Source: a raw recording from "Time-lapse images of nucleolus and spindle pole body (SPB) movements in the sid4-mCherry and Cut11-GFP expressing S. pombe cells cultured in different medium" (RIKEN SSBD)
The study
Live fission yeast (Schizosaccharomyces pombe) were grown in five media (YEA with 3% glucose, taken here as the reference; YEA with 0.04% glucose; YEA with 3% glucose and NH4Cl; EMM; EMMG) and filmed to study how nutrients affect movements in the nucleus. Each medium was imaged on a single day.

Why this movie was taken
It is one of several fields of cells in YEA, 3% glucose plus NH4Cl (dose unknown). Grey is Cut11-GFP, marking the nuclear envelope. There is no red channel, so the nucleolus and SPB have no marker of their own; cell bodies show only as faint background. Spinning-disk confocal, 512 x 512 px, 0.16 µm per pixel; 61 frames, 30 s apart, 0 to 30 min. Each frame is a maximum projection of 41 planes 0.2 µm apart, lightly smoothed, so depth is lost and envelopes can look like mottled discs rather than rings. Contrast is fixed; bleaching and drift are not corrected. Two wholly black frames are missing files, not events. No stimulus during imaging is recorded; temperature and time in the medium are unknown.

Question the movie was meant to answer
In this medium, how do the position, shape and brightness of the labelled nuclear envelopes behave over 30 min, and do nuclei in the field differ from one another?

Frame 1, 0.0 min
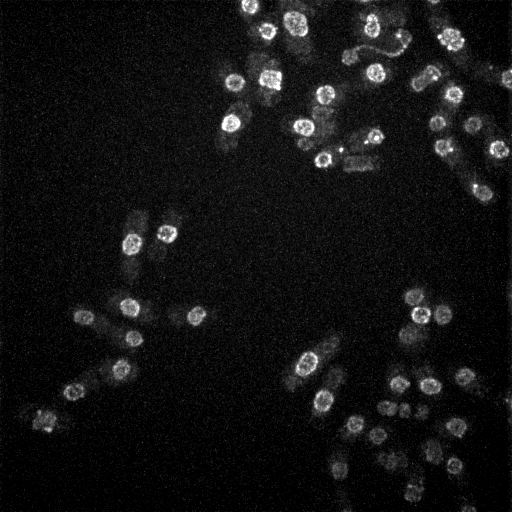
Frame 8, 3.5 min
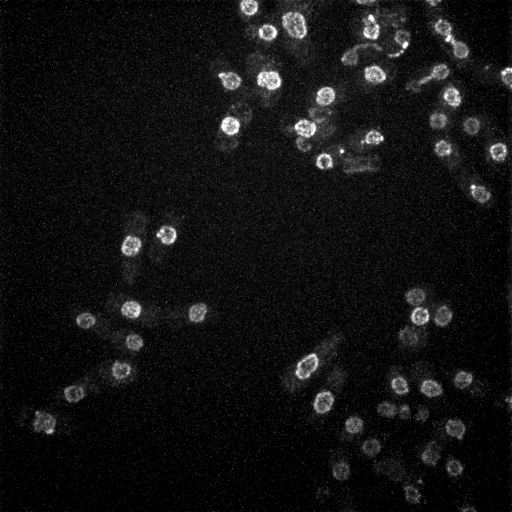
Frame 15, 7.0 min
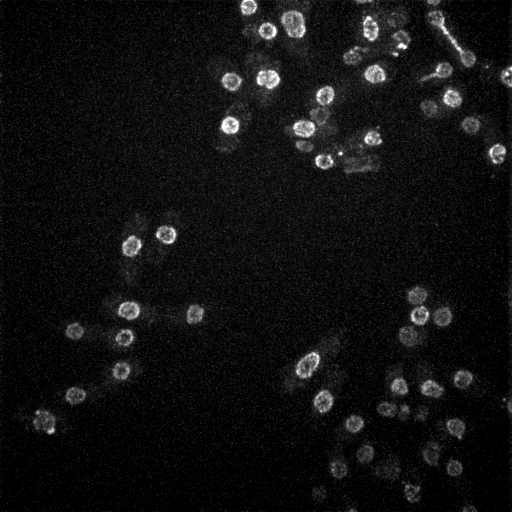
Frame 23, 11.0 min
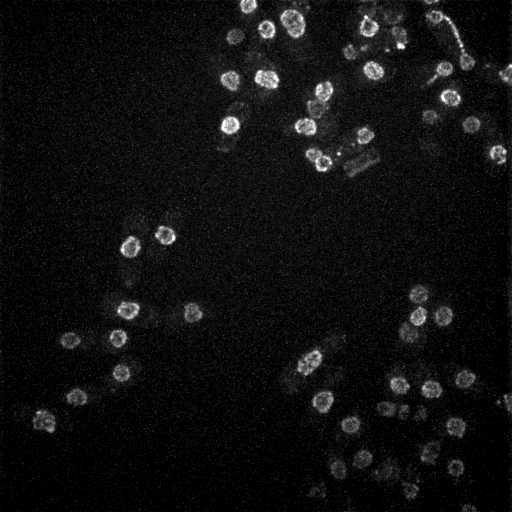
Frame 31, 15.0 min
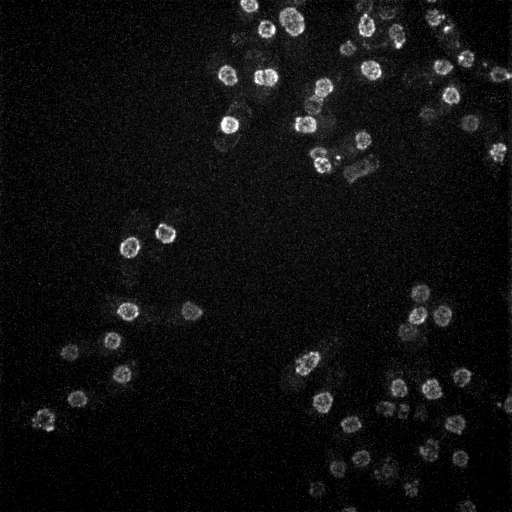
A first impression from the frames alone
An isolated Cut11 spot lies off any nucleus and lasts the whole movie, possibly a long-lived remnant of an earlier nuclear bridge. Seen: a compact bright spot sits clear of both nuclear outlines from 0 to 30 min. At 0 min the two flanking nuclei are about 9 µm apart, close to the final separation of the far-right anaphase lobes. The spot, and a second fainter one near the spotted nucleus, lie nearly on the line joining them. The second spot fades within about 6 min while the spotted nucleus loses its brightest foci. Inference: these may be sisters that divided just before filming, with the spot left from their Cut11-labelled bridge. Most other bridge fragments here fade within minutes, so a remnant lasting 30 min or more would be unusual. The notes do not mention this spot.

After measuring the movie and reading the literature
Bright dot persists off nuclei for 30 minutes
In one yeast cell group, one tiny green dot stayed apart from the two nearest bright nuclei in the flattened image for most of a 30-minute film, longer than three envelope scraps followed after nuclear division, but what it is and where it came from were not tested.

Tests the bridge claim needs and that cannot be run here: depth (only maximum projections are supplied), the earlier division (before filming), a second envelope marker, a septum or cell-wall stain, and an unlabelled strain. The cause is therefore untested.

What is seen is one compact dot in one cell group: 59 of 59 usable frames by follower, 56 of 59 by a stricter detector. It is near diffraction-sized (about 0.48 µm) and moves with its group. Its centre stays 2.5-3.4 µm from the left nucleus centre in 20 of 20 sampled frames, with lower signal between. Projection cannot create a persistent moving dot from nothing, but it can hide a thin connection or place an envelope fold from another depth in apparent isolation. A dim third nucleus adjoins the dot around frames 41-53, so that rival stays open. Contrast clipping hides early brightness; averaging was used only for the cytoplasm profiles.

Are the flanking nuclei sisters? They start 9.0 µm apart, with the dot 0.38 µm off their line. In frames 1-13 the signal dips half-way, as at a septum. But the discrete dip does not recur in frames 39-51, the dot is about 1.3 µm from it, and chance collinearity was not tested. The knob on the right nucleus resembles those left by broken bridges. Sisters are plausible, not shown.

Is it a remnant? Three of three detached fragments followed, from three bridges, were faint or lost within about 9 min: 5.5 and 3.5 min in this movie, and one by eye in 3YEA_field12. That makes a 30-min fragment exceptional, or makes this something else. Some fragments may have merged with nuclei. One dimmer off-nucleus dot preceded a bridge on its neighbouring nucleus, which weakly favours another origin.

Against a stable body: the dot falls to 0.50 of its early signal, more than 7 of 7 nuclei (0.55-0.96). Against left-cell ownership: its short-term motion correlates better with the right nucleus.

The other five movies gave 0 of 5 equivalents, but with weak power; one spot against a nucleus for about 30 min is the nearest.

I favour a cytoplasmic body of unknown origin (50%) over a bridge remnant (20%), a hidden envelope connection (15%) or autofluorescence (12%). The record is silent and its paper was not found. Nearest opened paper: PMC10659188, nucleus-derived cytoplasmic puncta in mutant or stressed cells. What is left as new is one unexplained dot, of low interest without the z-stack.

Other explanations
1. Long-lived remnant of an earlier bridge between these nuclei, about 20%. For: near-collinear; in frames 1-13 the cytoplasmic signal dips at 4.5 of 9.0 µm, as a septum would; the right nucleus has a bright knob facing the dot. Against: no bridge filmed; the dot is about 1.3 µm from the dip, not at the midpoint; in frames 39-51 there is no discrete dip, only a broad low zone from about 3.8 to 5.4 µm; the pair was chosen after seeing the dot and no chance level for collinearity was tested; 3 of 3 detached fragments I followed faded or were lost sooner: frames 15-26 (5.5 min) and 30-37 (3.5 min) in the main movie, and by eye bright at 50-54, nearly gone at 59 in 3YEA_field12. Those fragments could also have merged or moved in depth.
2. Thin projection, or envelope at another depth, about 15%. For: maximum projection; a dim third nucleus adjoins the dot at about frames 41-53. Against: the dot is present before and after.
3. Autofluorescent granule or debris, about 12%. For: no unlabelled control, no red channel; a faint green object of another kind occurs in EMMG; the neighbouring box-shaped cell looks abnormal. Against: it moves with the cell group within faint cytoplasm.
4. Nucleophagy product, about 3%. Reported mainly under nitrogen starvation, unlike this rich medium; no autophagy marker.
Camera hot pixel: excluded, it moves about 10 px and spans a PSF.

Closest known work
Nearest opened: PMC10659188 (passages read). Cytoplasmic nucleus-derived puncta (Bqt4, Pus1) accumulate in yep1-deleted S. pombe under starvation or DTT; a smaller number in DTT-treated wild type, none in starved wild type. Same: dots of nuclear origin in the cytoplasm. Differs: marker, mutant, stress. Left as new: only one Cut11-channel dot of unproven identity lasting at least 30 min without a recorded stress.
PMC8129912 (passages read): midzone pore disassembly and local envelope breakdown at the S. pombe bridge. Explains the breakages here; the passages read describe no 30-min fragment.
PMC11148042 (passages read): Nup60-mCherry loss in the anaphase midregion, delayed in taz1-deleted cells at 19 °C. No long-lived cytoplasmic dot in the passages read.
PMC13201548 (passages read): envelope protrusions released into the cytosol in starved cells. Differs: starvation, autophagy markers.
PMC4735346 (opened, no match to search terms).
PMC8967992 (not opened, abstract only): pore distribution.

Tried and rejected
Hot pixel: rejected. Second spot as a free fragment from the start: rejected, it is a knob on the right nucleus until about frame 8. Motion correlation for ownership: inconclusive. Septum dip: seen in frames 1-13, not repeated as a discrete dip in frames 39-51. Right-nucleus distance of 0.7 µm at frames 60-61: withdrawn, probable tracker capture. Gaussian intensity: unreliable under saturation; aperture sums are clipped too, and may include the faint neighbouring dot. Nucleus trace 'e' and follower trace 'x' failed and were dropped; the second-spot and far-right follower traces merge with nuclei late, so only images or early frames were used. EMMG object shows no obvious magenta but is not a valid autofluorescence test.

